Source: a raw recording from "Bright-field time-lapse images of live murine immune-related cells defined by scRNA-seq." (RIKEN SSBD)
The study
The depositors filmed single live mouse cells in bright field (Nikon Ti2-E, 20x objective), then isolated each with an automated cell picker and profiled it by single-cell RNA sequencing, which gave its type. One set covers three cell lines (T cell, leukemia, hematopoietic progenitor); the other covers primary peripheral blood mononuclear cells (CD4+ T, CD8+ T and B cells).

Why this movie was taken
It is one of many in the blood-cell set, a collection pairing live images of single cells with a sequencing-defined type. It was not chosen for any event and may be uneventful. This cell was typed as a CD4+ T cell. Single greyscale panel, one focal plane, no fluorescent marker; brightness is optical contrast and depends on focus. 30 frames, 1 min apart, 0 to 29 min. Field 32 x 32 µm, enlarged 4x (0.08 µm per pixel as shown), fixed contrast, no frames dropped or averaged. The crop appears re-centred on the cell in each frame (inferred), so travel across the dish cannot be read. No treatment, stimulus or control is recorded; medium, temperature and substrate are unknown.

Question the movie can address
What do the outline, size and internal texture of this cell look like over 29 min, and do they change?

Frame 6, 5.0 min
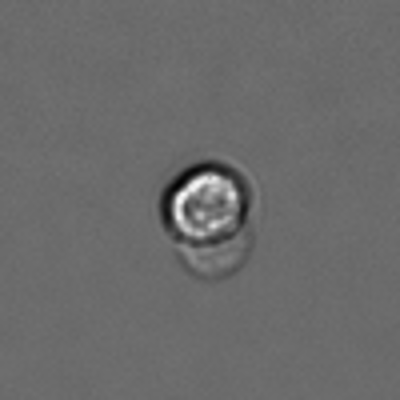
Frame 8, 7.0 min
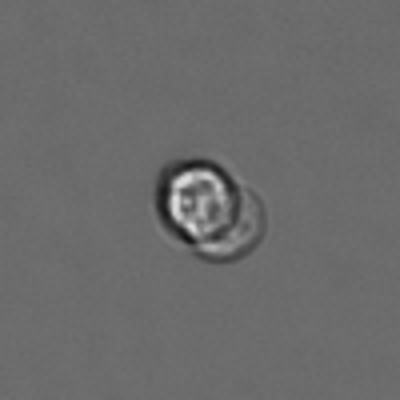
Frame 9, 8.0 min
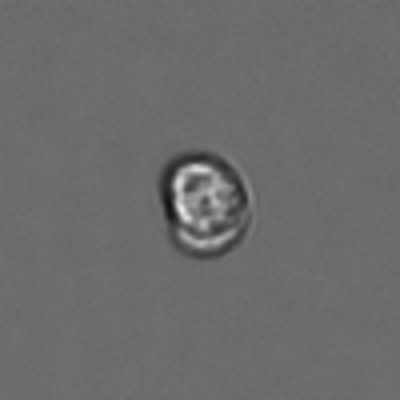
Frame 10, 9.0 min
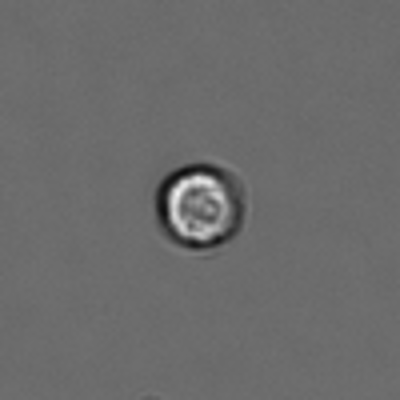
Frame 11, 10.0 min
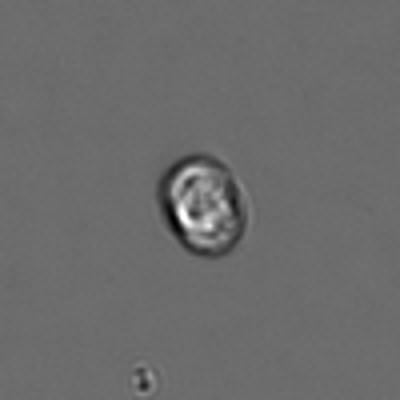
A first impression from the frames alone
The double image may be the cell crossing a seam between two blended mosaic tiles, which would give a motion record within each minute. Seen: the second image starts very faint at 4 min, reaches near-equal strength at 11–12 min and fades by 17–18 min. Through this change one image stays on the same side. The weaker image lies below the body at 4–8 min and above it at 14–17 min, as expected if the two images swap dominance and keep their order. Specks pass upward, so the cell moves downward relative to them, along the same broad axis as the offset. Inference: a smooth weight ramp is what linear blending gives across an overlap of stitched tiles. If the upper tile was exposed first, the 2–3 µm offset is real movement over a fraction of a minute. The notes identify two exposures but do not explain the changing weights. Other movies in the set may contain the same false lobes, which could mislead shape-based cell typing.

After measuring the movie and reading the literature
Apparent second cell is a stitching ghost
For about 14 minutes this T cell seems to grow a second body, but it was crossing a strip where two overlapping photographs had been faded into each other, so the same cell was printed twice, most likely because it moved between the two shots.

A mouse CD4+ T cell seems to gain a second body at 4 min, become a doublet by 11-12 min and lose it by 18 min. The cell did nothing of the kind. It was crossing a strip where two exposures had been blended according to position, as tile stitching does. No mosaic or tile timestamps are available, so stitching itself is inferred.

The key evidence is in the empty background. Averaging two independent exposures lowers noise, to 71% at equal weight. Here noise falls smoothly to 72% and recovers, with a top-to-bottom gradient inside single frames that reverses midway.

Although the crops are re-centred, a fixed background texture can be registered between frames. It gives a path of 184 um downward in 29 min, median 6.2 um/min. On that path noise fits a linear blend about 103 um long. In 3 of 3 movies with a ramp, position explains noise better than time (R2 0.95, 0.94, 0.94 against 0.85, 0.87, 0.55), and within-frame gradients have the predicted size (slopes 0.98, 0.94, 1.02). In the main movie the ramp predicts the second image's strength in 11 resolved frames (r=0.986; ignoring side, 0.95). Image order never changes, in 11 of 11; only dominance does, as the first reader proposed.

Of 5 other movies, 2 show the ramp (a B cell, left-right; a CD4+ T cell, top-bottom), 2 do not, including a cell that travels about 65 um, and 1 is unclear because its noise is tilted throughout. Ghosts are weaker there: 6 of 18 overlap frames in the B-cell movie beat all unblended frames, and its ghost weights did not follow the prediction overall (r=0.25); the T cell was judged by eye.

That the offset is motion within the minute is likely, not established. The lower image lies along the direction of travel, and the mean offset implies about 15 s between tiles (10.6-18.1 s). Offsets vary between minutes, unlike a fixed misalignment, but correlate weakly with neighbouring steps (r=0.54), and a background-doubling test looked undoubled in only 3 of 5 frames. Crawling or drift is unknown.

Averaging of raw exposures is therefore the proposed cause; the later enlargement and cropping cannot lower noise by position. The record does not mention stitching, and no paper was found. Blending in overlaps is standard (MIST, PMC5504007). In practice, some frames in at least this movie carry false lobes, and background noise can flag them.

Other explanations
(a) Real protrusion, bleb, uropod or division (<1%). Against: empty background loses noise as averaging predicts; the ghost matches the cell template; it swaps sides.
(b) A second, out-of-focus cell attached (about 1%). Against: it cannot alter background noise, and its strength would not follow dish position.
(c) Whole-field temporal averaging or a codec/denoising change (about 2%). Against: noise is graded within single frames, and position beats time in 3 of 3 movies.
(d) Stitching, but the offset is tile misregistration rather than motion (about 10-15%). Against: offset ranges from about 0.3 to 3 um between neighbouring minutes. A background-doubling test, now with positive controls, is only partly decisive: synthetic doubling gives 0.02 to 0.11 (20 controls), the null -0.05 to 0.01, and the real frames 0.035, 0.033, -0.003, -0.016, 0.000. So 3 of 5 look undoubled and 2 of 5 fall within the doubled range. Varying misregistration is not excluded.
(e) Focus change. Against: it does not lower noise by 1/sqrt2 or add a second rim.

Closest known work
Nearest opened: PMC5504007 (MIST; passages read). Same: stitches time-lapse mosaics, applies linear or non-linear blending in overlaps, cites 'Mosaics of scenes with moving objects'. Differs: the passages found do not discuss doubled motile cells or a noise signature.
PMC7406032 (EVOS tiled images; opened, passages read). Same: stitching artefacts mislead cell analysis. Differs: illumination grid and distortion, not duplicated moving cells.
PMC4732040 (video stitching; abstract only, not opened). Same: ghosting from moving foreground in an overlap is known. Differs: surveillance video.
PMC11520405 (PostFocus; abstract only, not opened): label-free time-lapse of immune cells; about focus.
Left as new: only that this collection contains such frames, and that background noise and texture identify them and restore the path.

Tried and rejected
The first two-template fit used a mis-centred template; discarded. The full-image fit had local optima for faint ghosts (frames 5, 17, 18; correlation with prediction 0.40 over 9 frames); replaced by the rim-only fit and kept only for small offsets, though it also returns 0.6-1.2 um offsets in unblended frames, so offsets of that size mean 'unresolved'. Template frames 5 and 14 lie inside the overlap. Choosing the rim-only fit after the full-image fit disagreed is a post hoc step, supported by synthetic blends. Registration at +/-40 px failed for frames 7-8 and was redone at +/-70. plate5_23 positions were rank-deficient (27 of 30), so single-step shifts were chained; because its path is diagonal, a ramp on the other axis fits nearly as well (R2 0.90 against 0.94), and only the within-frame gradient fixes its direction. The two-image fit in plate5_23 failed overall, and its vertical offsets are not consistently along the direction of travel. Crawling against passive drift was not resolved.

